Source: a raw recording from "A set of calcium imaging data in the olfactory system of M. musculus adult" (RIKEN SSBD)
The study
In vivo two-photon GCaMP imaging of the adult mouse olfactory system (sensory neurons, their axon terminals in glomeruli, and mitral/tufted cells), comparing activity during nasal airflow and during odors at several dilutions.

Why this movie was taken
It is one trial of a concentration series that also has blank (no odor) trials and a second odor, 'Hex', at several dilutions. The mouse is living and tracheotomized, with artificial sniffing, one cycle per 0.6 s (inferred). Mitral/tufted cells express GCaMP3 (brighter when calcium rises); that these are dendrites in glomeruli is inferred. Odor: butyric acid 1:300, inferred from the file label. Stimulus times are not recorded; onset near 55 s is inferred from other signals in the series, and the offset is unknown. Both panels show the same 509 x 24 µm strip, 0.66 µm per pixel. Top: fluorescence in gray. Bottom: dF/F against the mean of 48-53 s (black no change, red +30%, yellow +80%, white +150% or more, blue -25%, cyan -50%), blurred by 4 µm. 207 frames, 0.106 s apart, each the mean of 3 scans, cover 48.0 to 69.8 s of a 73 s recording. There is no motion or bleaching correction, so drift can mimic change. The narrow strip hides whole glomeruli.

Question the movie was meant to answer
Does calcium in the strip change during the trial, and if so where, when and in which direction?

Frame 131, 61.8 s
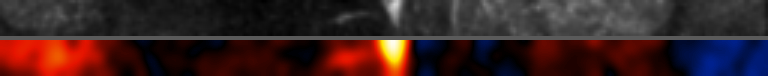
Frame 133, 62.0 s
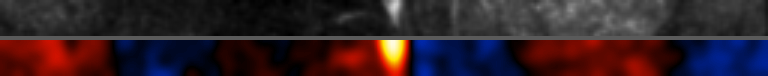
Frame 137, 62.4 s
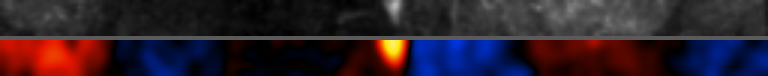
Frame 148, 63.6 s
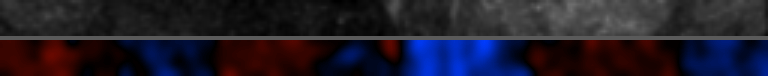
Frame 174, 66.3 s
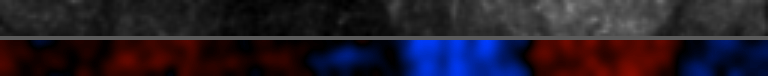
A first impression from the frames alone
A strongly excited group of tufts drops below baseline after odor and loses its sniff rhythm for at least 7 s while adjacent tufts keep theirs. Frames: after exceeding 100% dF/F, the second group sits about 15% below its pre-odor mean from about 62.4 s to the end with almost no sniff swing. The half beside the dark gap still cycles, and the border between them is sharp. The similarly excited first group has only a shallow undershoot and recovers. Inference: airflow reaches the nose but no longer engages these tufts. Candidates are receptor-specific fatigue, presynaptic silencing, long-lasting local inhibition or cellular after-hyperpolarisation. Excitation strength alone does not predict the outcome, because the first group differs. Drift could set the level but would not easily remove a rhythm locally.

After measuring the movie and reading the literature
Smell-relay dendrites stop following sniffs after odor
In one recording, after a strong smell that excited it, a patch of mouse smell-relay dendrites fell below its resting brightness and almost stopped following the sniffing rhythm for at least about 7 seconds, while the patch next to it kept following every sniff.

Mitral and tufted cells, the output neurons of the olfactory bulb, follow sniffs even in clean air; part of this rhythm is thought to start with sensory neurons that respond to airflow (literature cited). This trial shows one case in which it nearly disappears after a strong odor. What could not be tested comes first: there is no second butyric acid trial, no dose series and no view of the sensory input, so the cause is open.

In 1 of 1 butyric acid trial, the second odor-excited group falls through baseline at 61.8 s and stays 20-26% below it, depending on intensity scale, until the movie ends. Its sniff swing drops from 9.1% to 0.8%. All 9 of its 9 blocks keep 18% or less, while 10 of 10 blocks in the neighbouring half keep 98% or more. The transition spans about 8-16 µm.

The raw data did not become this by processing, as far as can be tested. The strip is a single scanned plane, not a projection. Averaging three scans blurs all columns of a frame alike and cannot silence one group. The loss is the same in raw gray values and without fitting a frequency. Lateral shift is at most one pixel and texture persists. The excerpt does hide recovery, because it stops at 69.8 s. In the four other movies the group keeps 87-100% of its rhythm, though Hex inhibits it and so is not a matched control.

Two parts of the first reading change. The first odor group is not spared: 8 of 8 blocks keep only 38-57% of their rhythm. And the claim that excitation strength does not predict the result fails, because the ranking of the two groups depends on normalisation.

That air reaches the nose but drives these tufts poorly is supported by the cycling neighbours. In the second group the undershoot looks like missing sniff-driven calcium: about three units of level per unit of rhythm, as in Hex suppression. Against generalising this, the ratio is 1.5 and 0.9 in other suppressed cases, and the first group rises in level while its rhythm falls.

I favour reduced sensory input after strong drive (about 45%). Local inhibition (about 30%) is close: the right-edge unit loses its rhythm during odor and needs about five seconds to regain it. A silent state of the output cells (about 15%) has precedent in rats.

The nearest paper opened, PMC4585128, shows minutes-long odor habituation attributed to the periphery. What may be new is the near-loss of the clean-air rhythm in one unit beside an intact one. The probable source could not be read and the search was incomplete. The decisive test is imaging sensory terminals of this glomerulus across repeats and dilutions.

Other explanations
1) Lasting local inhibition in the bulb, about 30% (raised). For: in the same trial G4's rhythm falls to 7% during odor (29) and returns slowly: 1.6, 3.3, 5.3, 7.2, 8.4% at 62.9-68.3 s (12). Hex suppresses G2. Against: G4 is nearly back by 68 s while G2 is still near zero, and G2 is back by about 64 s after Hex; but Hex suppression is shallower (40-59% kept), so the comparison is not matched.
2) After-hyperpolarisation or a switch to a silent state of mitral/tufted cells, about 15%. For: rat mitral cells have long silent periods (PMC4254087). Against: reported asynchronous among neighbours, whereas 9 of 9 G2 blocks fall silent together.
3) Residual butyric acid on the receptor, about 7%. G2's response ends promptly at 61-62 s, though a process at x about 390 stays bright to about 63.5 s.
4) Drift, defocus, bleaching or display, under 3% (8, 16, 38).
5) Slow spontaneous wandering unrelated to odor, under 3%: the lowest 3-s G2 amplitude in the blank is about 8% (16, 38). One blank only.

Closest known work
NEAREST OPENED: PMC4585128 (passages read, 19). A 30-s odor reduces later glomerular odor responses for minutes (70% of baseline at 1 min), attributed to peripheral sensory adaptation. Same: odor aftereffect on glomerular drive. Left as new: the affected signal is the clean-air sniff rhythm of mitral/tufted dendrites, nearly lost in one unit with a fall below baseline and a sharp border.
- PMC8474650 (passages read, 24): mitral/tufted output adapts to repeated 3-s odors while the input map changes little in an example; favours a bulb contribution.
- PMC8578712 (passages read, 22): suppression of mitral/tufted glomerular calcium persists under GABA-B block and is abolished by APV+NBQX. Measured up to 0.5 s after odor.
- PMC7378796 (passages read, 20): sniff-locked calcium in terminals and mitral/tufted cells; no post-odor loss in passages seen.
- PMC4254087 (passages read, 27): long silent periods of mitral cells, asynchronous between neighbours, not tied to odor offset.
- PMC11908152 (passages read, 30): stronger excitation goes with more suppression in other glomeruli, during odor.
- PMC6397952 (passages read, 33): coding of concentration decrements per sniff.
- PMC3432043 (passages read, 28): membrane-potential oscillations versus respiration-related discharge in mitral/tufted cells at different excitability; no odor aftereffect seen.
- PMC3610170 (23), PMC8369031 (36), PMC7335155 (32): passages read, nothing on this. PMC4219419 (31), PMC3027679 (37): opened, no match.
- Connelly 2015, Grosmaitre 2007 (cited in 20, not opened): receptor-linked mechanosensitivity.

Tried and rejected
- WITHDRAWN: 'excitation strength does not predict the outcome'. G1 exceeds G2 in dF/F (+224% vs +165%), but G2's rise is larger in absolute units (0.276 vs 0.128) and they are nearly equal relative to each unit's own pre-odor swing (17.3 vs 18.2); with an added offset of 0.05, G2 exceeds G1 (+127% vs +119%) (38). The ranking depends on the normalisation, so this claim of the first reader and of my earlier draft is not supported.
- WITHDRAWN: 'level and rhythm are one event' as a general statement. It fits G2 and Hex suppression, not G1, G3 or G4 during butyric acid (29).
- CORRECTED: other-trial G2 amplitude after 62.5 s includes 6.1% (Hex900, window at 62.9 s), not a minimum of 6.5%.
- Movement or focus: best shift 0-1 px (16); only lateral shift was tested directly, depth is judged from retained texture.
- Display scaling: same result in raw gray (38). Clipping negligible (8).
- Loss of sniff drive: G3 and A0 keep the rhythm (11, 38).
- Failed steps: a registration call (12) replaced by integer search (16); another butyric acid trial unavailable (21); two literature searches over the limit (34, 35), so the literature check is incomplete.

